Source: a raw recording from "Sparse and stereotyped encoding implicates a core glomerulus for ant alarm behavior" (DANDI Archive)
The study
The authors image odour-evoked calcium signals in the antennal lobe, the brain's first smell centre, of living clonal raider ants (Ooceraea biroi). They give alarm pheromones, general odorants or paraffin oil (negative control), and ask how alarm pheromones are represented across glomeruli and how alike this is between individuals.

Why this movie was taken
It is one recording of many in that survey, not chosen for what it shows. A worker 97-104 days into adulthood (ObirOrco-QF2, 15xQUAS-GCaMP6s, ie1-DsRed) received the alarm pheromone 6-methyl-5-hepten-2-one (48%) from 2.3 to 7.3 s. GCaMP6s in olfactory sensory neuron axons brightens as calcium rises. Two-photon imaging of the right antennal lobe; up is lateral, right is anterior, though the picture may be rotated or mirrored. Left panel: fluorescence, dim planes brightened. Right panel: largest rise over the first two volumes, black (0% or less) to white (+167%); falls are not shown, and tissue movement or depth drift can cause speckle, patches or bright edges. Maximum projection of 8 of 33 planes, 15 µm apart, 35-140 µm deep. Sideways shifts were cancelled; bleaching was not corrected. One volume in 3 is kept: 40 frames, about 3.6 s apart, 0 to 141.5 s, so only frames 2 and 3 fall within the odour period. Pixels 0.385 µm; no printed clock or scale bar.

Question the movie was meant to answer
Does calcium in the antennal lobe change with this odour and, if so, where, when and for how long?

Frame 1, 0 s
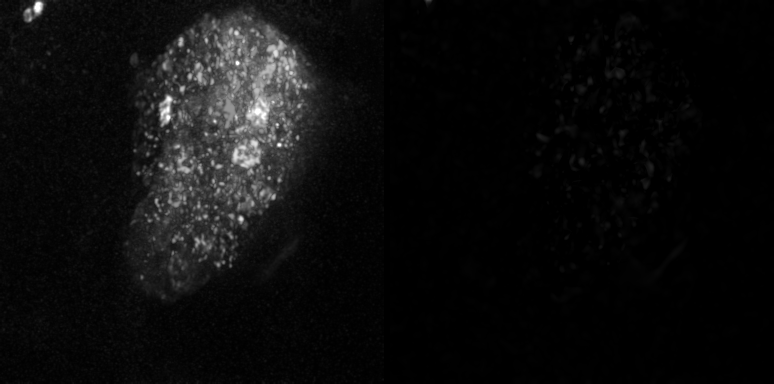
The antennal lobe is in its resting state here, before any odour arrives. Olfactory sensory neurons in the antenna send their axons into this lobe, and those expressing the same odorant receptor generally converge on one glomerulus, where they synapse onto projection neurons and local interneurons. From other work, clonal raider ants have roughly 500 glomeruli, reflecting a large receptor repertoire. Orco, the shared co-receptor, drives GCaMP6s here, so the signal reports calcium in sensory axons, the lobe's input, rather than projection neuron output. Odour binding opens receptor–Orco channels, the neurons fire, and calcium enters their terminals and promotes transmitter release. The experiment asks which glomeruli 6-methyl-5-hepten-2-one recruits, and for how long.

Resting GCaMP6s fluorescence already outlines the whole ovoid lobe, with a few strongly bright patches and many puncta. The patches may be glomeruli with dense axons, high expression or raised resting calcium; the puncta are probably axonal swellings or reporter aggregates. Brightness alone therefore does not mean activity. The rise map shows only faint, scattered specks and no glomerulus-sized response, as expected because this moment falls within its own baseline; the specks most likely reflect noise or slight tissue movement.

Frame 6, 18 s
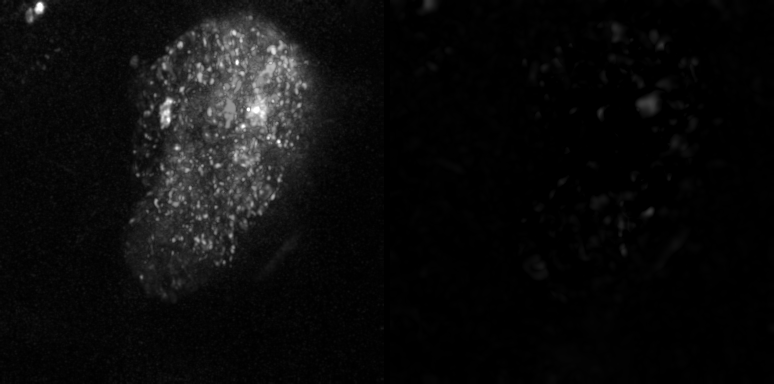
One small region of the lobe probably takes up calcium in its sensory terminals and holds it after the odour ends. A compact, glomerulus-sized rise, about 9 µm across, emerges by 7 s, late in the pulse, beside an axon patch that was already bright at rest. It strengthens to roughly 20% by 15 s while rises elsewhere drain away, and is still present at 18 s, almost 11 s after odour offset. If neural, this would mean a few receptor types are recruited, with firing prolonged by lingering odour or slow calcium clearance; GCaMP6s decay alone, typically a second or two, would not explain it. In another recording of this odour in this ant, a matching site also brightens, strongly from about 10 s, and stays bright for over 35 s, which supports calcium.

The wider patchwork at 4 and 7 s is less convincing. A strand outside the lobe brightens with it, so the brain probably shifted in depth, though brief odour responses may be hidden within it. A separate ring-like patch, bright at rest, loses about a fifth of its signal relative to the lobe; falling terminal calcium could explain that as well as movement could. Because the lasting rise adjoins bright tissue, drift could contribute there too; a return to baseline would favour calcium.

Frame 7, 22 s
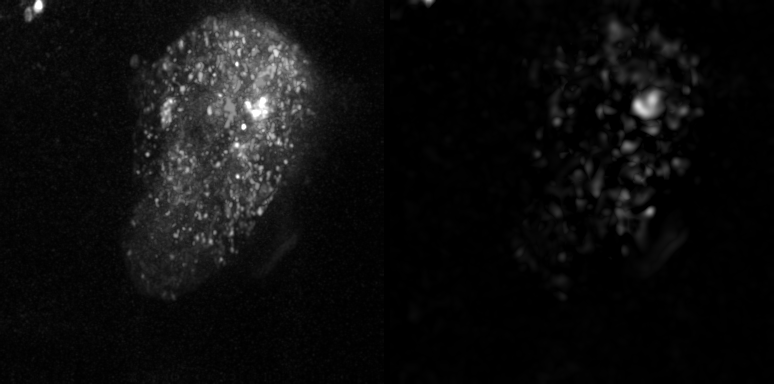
The brain most likely moves again here, but the first site rises far more than that movement alone has produced before. Almost 15 s after odour offset, the site that had held a modest rise brightens abruptly into a horseshoe, and its axon patch enlarges in the fluorescence view. At the same time, puncta rise across much of the lobe, the strand outside it brightens slightly, and patches that were bright at rest dim further. Axons of many receptor types are unlikely to fire together with a structure outside the lobe, whereas a depth shift would bring some axons into the sampled planes and take others out.

At the focal site, the rise averages about 60%, some six times the lobe-wide level. A lobe-wide rise of similar strength at 4 s left this place at only about 10%. Sensory terminals there probably still hold raised calcium, which the shift brings more fully into view. The horseshoe could reflect terminals around a glomerulus's rim, as in some other insects. A bright patch displaced from its baseline position remains possible, since this sudden step is faster than lingering odour or slow calcium clearance would predict.

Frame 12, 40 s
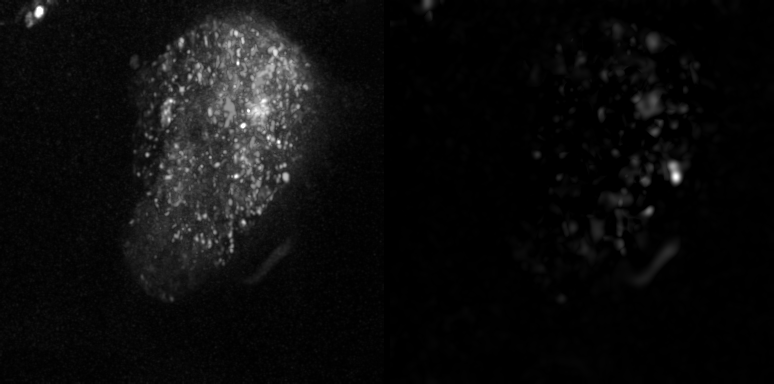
The first responsive site probably keeps some raised calcium through about 29 s and is losing it by 40 s, with movement of the brain superimposed. Its rise stays compact at 25 and 29 s, seven to nine times the lobe-wide level, while the surrounding patchwork nearly vanishes. It swells at 33 s together with puncta across the lobe, then fades at 40 s to its weakest over this interval. The surge therefore looks mechanical, but the site's persistence between surges and later decline support a slow sensory response. A stable depth offset beside bright axons could still mimic it.

Two other places brighten at 33 s. A crescent in the opposite half of the lobe appears with the lobe-wide surge and is almost gone by 40 s, as displaced axons would be. A small spot at the lobe's margin behaves differently: it emerges at 33 s and strengthens through 40 s while its surroundings dim. Sensory terminals there may be taking up calcium, perhaps through spontaneous firing, since onset comes about 26 s after odour offset. Alternatively, a bright axonal swelling has moved into the sampled planes; the strand outside the lobe also brightens at 40 s, so depth is probably still changing.

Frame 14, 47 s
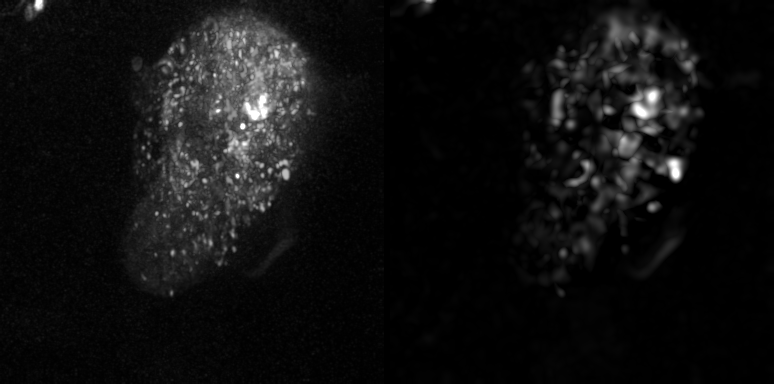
The brain probably shifts through depth again, carrying different axons into the sampled planes, so this lobe-wide resurgence is poor evidence for a new odour response. By 47 s, 40 s after odour offset, rises spread across the lobe, many puncta fade or are replaced, and the bright body outside the lobe moves toward the edge of the field. The crescent first seen at 33 s returns with the surge. The first site strengthens at 44 s and returns to its intense horseshoe at 47 s, much as at 22 s. A shape recurring with each large disturbance suggests a fixed, axon-rich structure, perhaps a glomerular rim, moving in and out of view. The site still stands out, but at 47 s by about three times the lobe-wide level against six at 22 s. That fits terminals whose calcium is slowly falling while movement uncovers them, although displacement alone could also give a bright horseshoe.

The marginal spot stays bright throughout, broadening at 47 s, while its surroundings change greatly. Its terminals could hold raised calcium, but a bright swelling displaced from its baseline position could persist similarly. Intermittent muscle contraction or haemolymph pumping might move the brain; neither is visible here.

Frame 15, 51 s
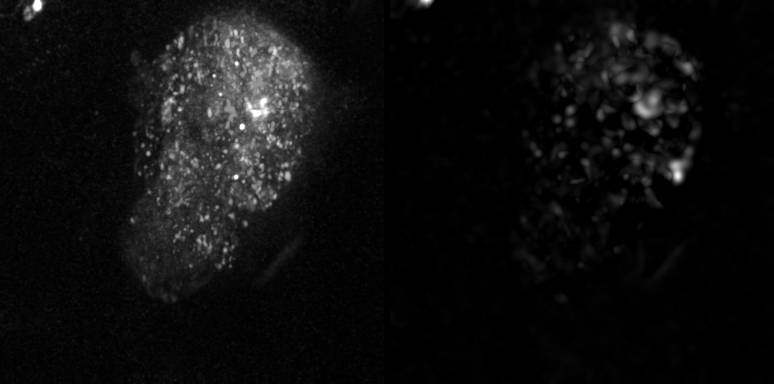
The brain probably settles partway back toward its earlier depth, so the surge seen at 47 s ebbs across the lobe at once. Many of the patches that had risen fade or are replaced by smaller ones, the strand outside the lobe thins and dims, and the bright body beyond the lobe comes further back into the field. GCaMP6s could lose this much signal in 3.6 s if firing stopped, but a strand outside the lobe fading in step with the sensory axons fits movement better.

The first site loses some of its intensity yet keeps its horseshoe outline, supporting a fixed, axon-rich structure whose brightness partly follows depth. It stays between four and five times the lobe-wide level, and only a little weaker than at 22 s, when the lobe was similarly disturbed. Its terminals may therefore still hold calcium 44 s after odour offset. The marginal spot spreads, remaining the strongest rise and now trailing along the lobe's edge. Terminals there may hold some calcium, but a shape that follows the border makes displacement of bright marginal tissue more likely, and nothing ties that spot to the odour.

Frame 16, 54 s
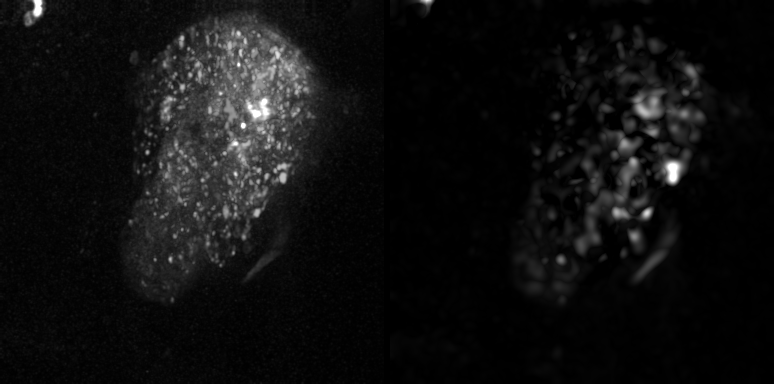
The brain probably tilts or shifts into yet another position, bringing different sensory axons into the sampled planes. In the half of the lobe nearest the outside strand, new paired patches and an elongated, partly ringed outline appear, while many patches at the opposite end fade. The strand brightens and broadens with them, and two of the brightest puncta inside the lobe disappear or dim. A late wave of firing, 47 s after odour offset, would not explain these losses or the change outside the lobe. My 51 s suggestion of settling toward an earlier depth therefore does not describe a lasting return.

The first site keeps its horseshoe at similar strength, as fixed axon-rich tissue near the pivot of a tilt could; a steady calcium rise there remains possible. The marginal spot surges into a compact double body, matched by a brighter swelling in the fluorescence view. Its terminals could be gaining calcium, but its slight inward displacement alongside the strand's change favours a bright swelling moving into the planes.

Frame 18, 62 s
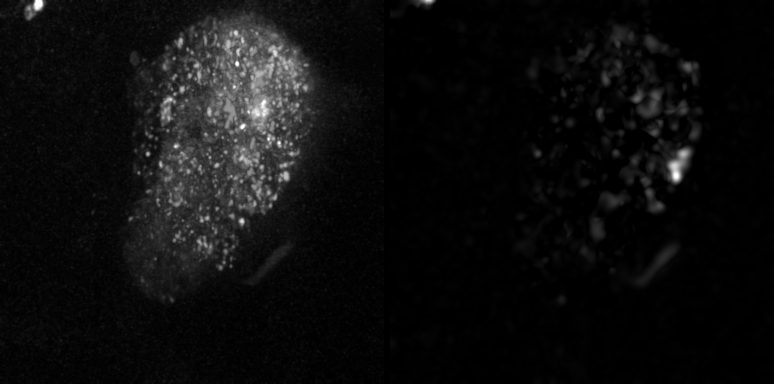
The brain probably returns toward its baseline depth, and most of the apparent calcium rises vanish with that move. The pattern largely holds at 58 s, though the paired patches near the outside strand are already breaking up. By 62 s rises across the lobe collapse together and the strand dims too, while fresh puncta appear in the fluorescence view of the lobe beside it. Loss of firing alone would not dim the strand or reveal new axonal swellings.

The first site now fades to a remnant of its horseshoe, and its axon patch shrinks, so it largely follows the rest of the lobe. That corrects my 54 s suggestion that it might sit near a pivot. It still stands at about three times the lobe-wide level, but is weaker than at 36 or 44 s, when the lobe was disturbed to a similar degree. Its terminals may thus be losing the last of a slow calcium rise as well as leaving the planes.

The marginal spot weakens less, staying the strongest rise, but its compact double body stretches along the lobe's edge, much as at 51 s. Raised terminal calcium may contribute, though a shape changing with depth favours displaced bright tissue. At 55 s after odour offset, that spot offers no clear evidence of an odour response.

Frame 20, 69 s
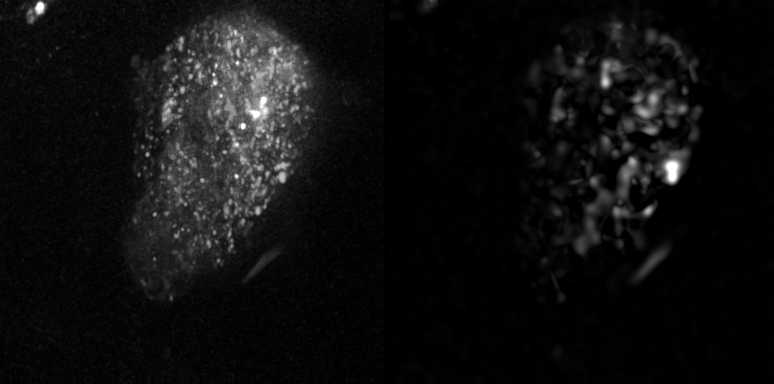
A single glomerulus-sized region may take up calcium on its own before the brain moves again. At 65 s a ring with one brighter spot on its rim appears in the lobe's rounded end, where only a faint trace existed before, while surrounding tissue, the marginal spot and the outside strand barely change. This is better evidence for sensory firing than the lobe-wide surges, with terminals perhaps lying around the glomerular rim. About 58 s after odour offset, spontaneous firing is more plausible than a delayed odour response, although a very local displacement could also draw a ring.

By 69 s the brain has probably shifted in depth: rises spread across the lobe, and the strand sharpens and brightens while the body outside the lobe dims in the rise map. The ring is reduced to a hook, so decay and movement cannot be separated. The first site's horseshoe partly returns as its axon patch brightens, but less strongly than at 54 or 58 s, when the lobe was about equally displaced. Its shape is fixed, whereas its strength may reflect remaining calcium. The marginal spot condenses into a double body much as at 54 s, favouring displaced bright tissue over renewed firing.

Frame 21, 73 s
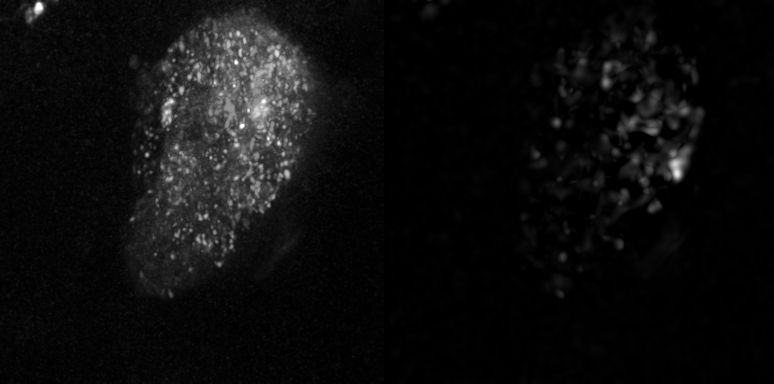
The brain probably moves back toward its baseline depth, much as at 62 s, and most of the apparent calcium rise drains from the lobe in one 3.6 s step. The strand outside fades to a blur in both views as sensory axons lose signal, while different puncta appear in the adjoining part of the lobe and along its opposite margin. A general stop in firing would not defocus the strand or reveal new swellings.

The first site's horseshoe sinks to a faint U and its axon patch dims, as expected of fixed tissue leaving the sampled planes. The marginal spot weakens and again stretches along the lobe's edge, repeating its shape at 51 and 62 s; this further favours displacement over sustained calcium.

The hook left from the 65 s ring dims but keeps its outline and brighter end. Calcium there may be decaying slowly, but a shape persisting 8 s through movement could equally be displaced axonal tissue, so my case for spontaneous firing is weaker.

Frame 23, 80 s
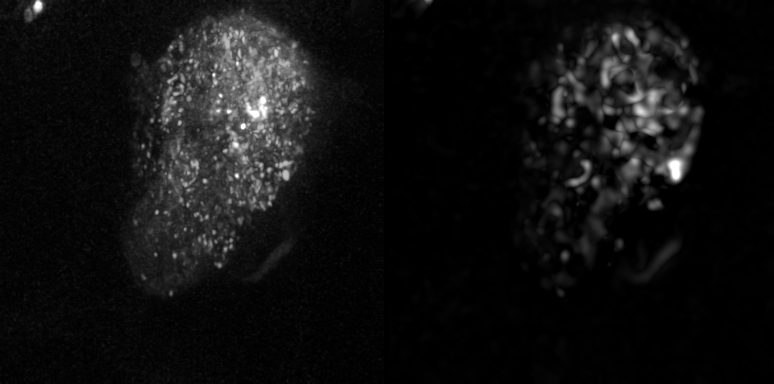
The brain probably shifts in two steps, the second carrying a different set of sensory axons into the sampled planes. At 76 s the strand outside the lobe sharpens while rises within the lobe stay weak. By 80 s they surge across the lobe, and the axon patch near the first site brightens strongly. A bright patch on the opposite margin breaks up in the fluorescence view at the same time, and the crescent seen with the surges at 33 and 47 s returns. Firing in many receptor types could raise calcium broadly, but this exchange of structures, 73 s after odour offset, favours movement.

The strand sharpening a step before the lobe's surge means it is an imperfect guide to depth; tilt or tissue deformation may move the two differently.

The marginal spot first stretches along the edge, then condenses and intensifies, as in earlier cycles. The hook left from the 65 s ring strengthens with its surroundings instead of decaying, further weakening my case for spontaneous firing there.

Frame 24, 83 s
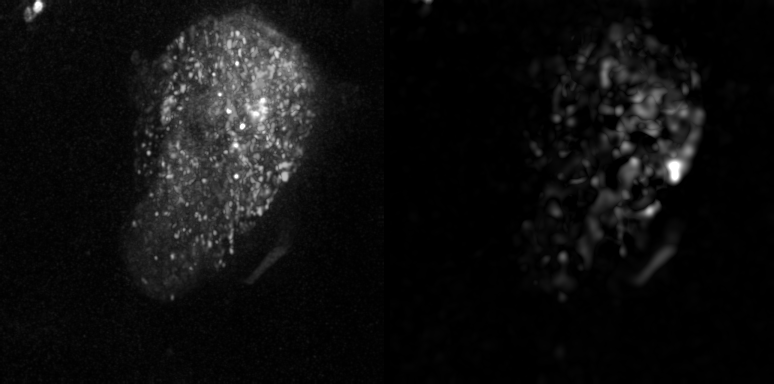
The lobe probably slides back partway through depth, so sensory axons that had entered the sampled planes leave again while others replace them. Rises fade across much of the lobe and the axon patch by the first site dims, yet the outside strand brightens and straightens, and a beaded line, probably an axon with swellings, appears in both views in the lobe's narrower half. A general fall in firing, 76 s after odour offset, would not produce these gains.

The crescent seen at 80 s shrinks to a sliver. A brief calcium transient could decay this fast, but the exchange of structures around it favours displacement. The hook from the 65 s ring only dims modestly, keeping its outline, as fixed tissue might.

The marginal spot stays compact and intense instead of stretching as in earlier ebbs. Its terminals may hold calcium partly independently of the lobe-wide movement, though it is too close to the map's ceiling to exclude a decline, and tilt could spare it.

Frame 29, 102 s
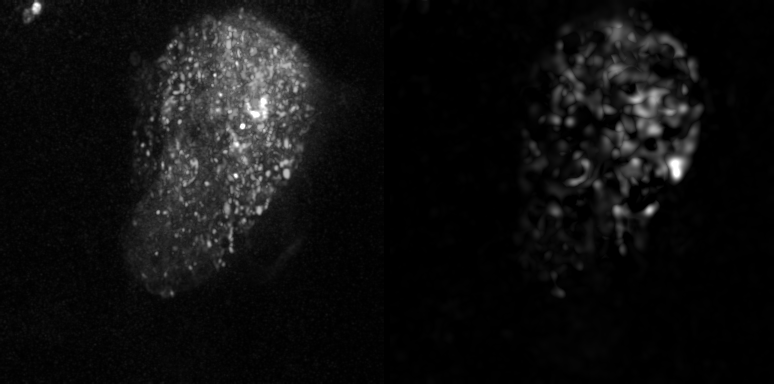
The brain probably rocks between two recurring depths, so sensory axons leave and re-enter the sampled planes together. Rises across the lobe ebb at 87 s, return at 91 s, dip slightly at 94 s and rebuild by 102 s. The beaded axon is replaced by other puncta during both ebbs and is back by 102 s, when the first site's axon patch also brightens. The marginal spot stretches along the edge at each ebb and condenses at each return, correcting my 83 s suggestion that it held calcium independently.

The outside strand keeps fading even as the lobe rebuilds, so the two probably tilt or deform differently.

The crescent is nearly lost at 87 s, reappears at 91 s and stays clear through the shallow 94 s dip. It has come and gone with the lobe-wide surges since 33 s, so displaced axons explain it better than independent firing about 84 s after odour offset. The hook from the 65 s ring fades at 87 s and does not clearly return, leaving its origin unresolved.

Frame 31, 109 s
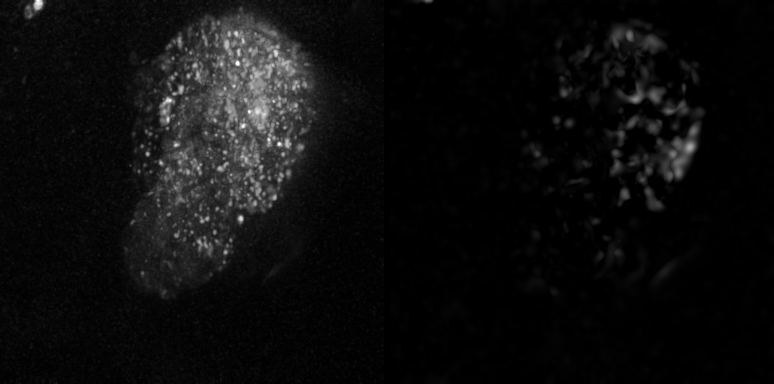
The brain probably holds one displaced depth until 105 s, then drops back toward its baseline depth, so many sensory axons leave the sampled planes within one 3.6 s step. Rises stay broad or strengthen slightly at 105 s, then collapse by 109 s as the first site's axon patch dims. Meanwhile a bright patch and other puncta reappear on the opposite margin, and the outside strand gains in the rise map. Reduced firing about 102 s after odour offset would not produce those gains. The beaded axon disappears a step before the collapse, so the lobe probably tilts or deforms as well as shifting.

After the collapse the first site barely exceeds the lobe-wide level. At 62 and 73 s, with the lobe similarly quiet, it stood two to three times above it. Any slow calcium rise in its terminals has therefore probably ended, although lasting displacement could also have taken it from view.

The marginal spot again spreads along the edge as the lobe ebbs, repeating its earlier cycle. The crescent strengthens at 105 s and vanishes with its surroundings at 109 s, as displaced axons would.

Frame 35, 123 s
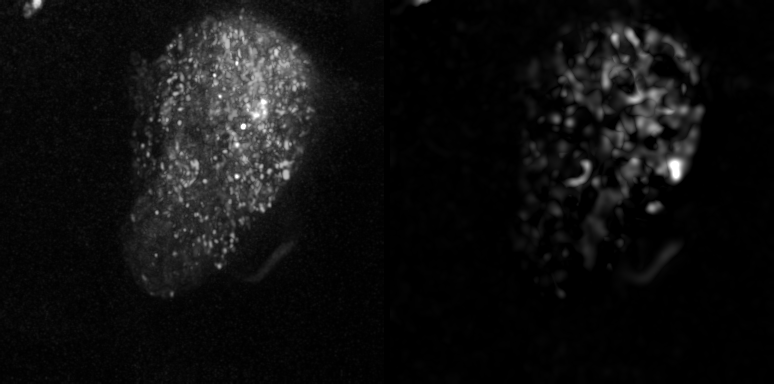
The brain probably rests near its baseline depth until about 116 s, then shifts in two steps that carry a different set of sensory axons into the sampled planes. Rises stay sparse and the marginal spot stays stretched along the edge. At 120 s a beaded line and adjoining band appear locally in the lobe's narrower half while the outside strand dims. By 123 s rises surge across the lobe, the first site's axon patch brightens, the opposite margin's bright patch breaks up and the strand sharpens. Widespread firing 116 s after odour offset would not explain this exchange. The narrower half also changed a step before the 109 s collapse, so the displacement may start there as a tilt or deformation.

The crescent returns in its earlier shape as the marginal spot condenses. Its repeated appearance with the lobe-wide surges favours fixed axonal tissue. The first site also rises with the surge, but less than when the lobe was similarly displaced at 102 s, consistent with terminals that no longer hold extra calcium.

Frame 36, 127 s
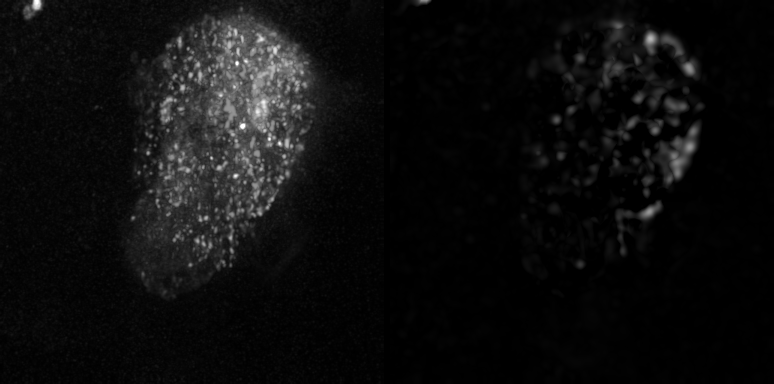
The brain probably swings back toward its baseline depth, so most of the sensory axons that entered the sampled planes by 123 s leave again within one 3.6 s step. Rises collapse across the lobe, the crescent disappears and the axon patch by the first site dims, while the opposite margin's bright patch re-forms. Reduced firing, nearly 120 s after odour offset, could explain the losses but not that gain.

The return is probably uneven. As the outside strand vanishes, a beaded line joined to a brighter segment appears in the lobe's narrower half, resembling the intermediate state at 120 s, and an arc with brighter ends stands out at the rounded end. Tilt or deformation could expose these axons briefly; local calcium entry at the arc is possible but unsupported.

The marginal spot loses its intense core and spreads along the edge as in earlier ebbs, again behaving like displaced bright tissue rather than terminals holding calcium.

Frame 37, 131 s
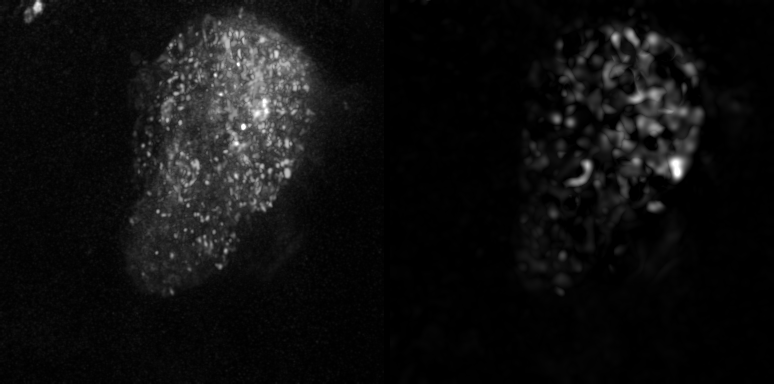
The brain probably swings back to its displaced depth within one 3.6 s step, so the set of sensory axons sampled at 123 s largely re-enters the planes. Rises return across the lobe and the axon patch by the first site brightens, while the opposite margin's bright patch breaks up, the beaded line disappears and the arc at the rounded end fragments. Widespread firing about 124 s after odour offset would not explain those losses. The body outside the lobe also comes further into the field, but the outside strand is only a faint blur, again an imperfect guide to depth.

The marginal spot condenses from its stretched form into an intense double body, and the crescent returns in its earlier shape. In the fluorescence view the crescent lies along one side of a ring of axonal puncta, possibly a glomerular rim. This further favours fixed terminals shifting relative to their baseline position over renewed calcium entry.

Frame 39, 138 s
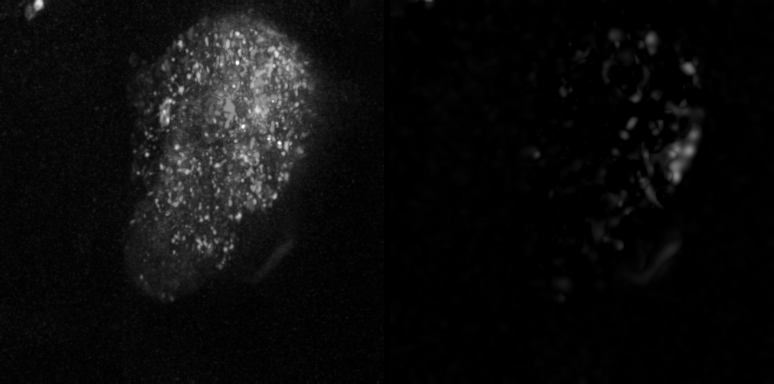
The brain probably holds its displaced depth through 134 s, then swings back toward its baseline depth by 138 s, so many sensory axons leave the sampled planes within one 3.6 s step. At 134 s the rises, crescent and compact marginal spot persist, but the outside strand sharpens and the axon patch by the first site is already dimmer, so parts of the tissue shift early. By 138 s rises collapse across the lobe and the crescent vanishes, while the opposite margin's bright patch re-forms and the strand stays sharp. Falling activity about 131 s after odour offset would not explain those gains.

The marginal spot again spreads into a beaded band along the edge, repeating its earlier cycle. At the rounded end, faint arcs remain around a dark core that was flanked by brighter patches at 131 and 134 s. They may trace axons around a glomerular rim, perhaps the structure that gave the 65 s ring, which would further weaken my case for spontaneous firing there.

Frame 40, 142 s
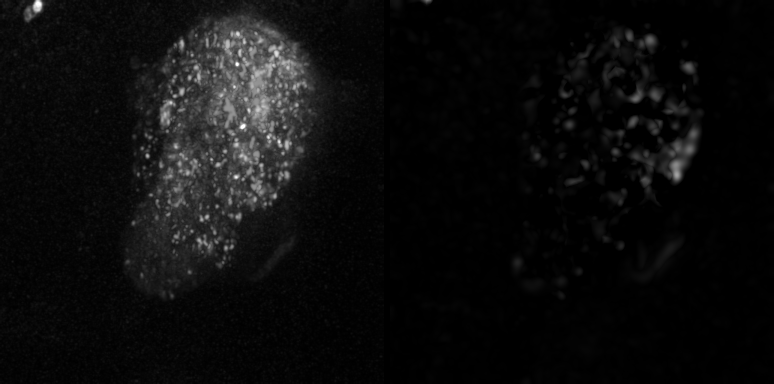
The brain probably starts another partial shift away from its baseline depth, so some sensory axons re-enter the sampled planes as others leave. Small, modest rises reappear across the rounded end and middle of the lobe, while the oblique streaks seen at 138 s break up, the opposite margin's bright patch dims slightly and the outside strand softens. Weak, scattered firing could add to the gains, but 134 s after odour offset this exchange favours movement. The marginal spot stays stretched along the edge, so the shift looks incomplete.

The faint arcs at the rounded end strengthen into a partial ring with a brighter lower rim, alongside their neighbours. This again suggests axons around a glomerular rim rather than local calcium entry.

Over the whole recording, one glomerulus-sized site probably responded to the odour. Its rise stood about five to six times above the lobe-wide level from 11 to 40 s, two to three times from 62 to 105 s, and has now come down to that level. Movement modulated it throughout but does not by itself predict that slow decline. Lasting displacement remains an alternative, and a weak or brief response elsewhere could have been masked.

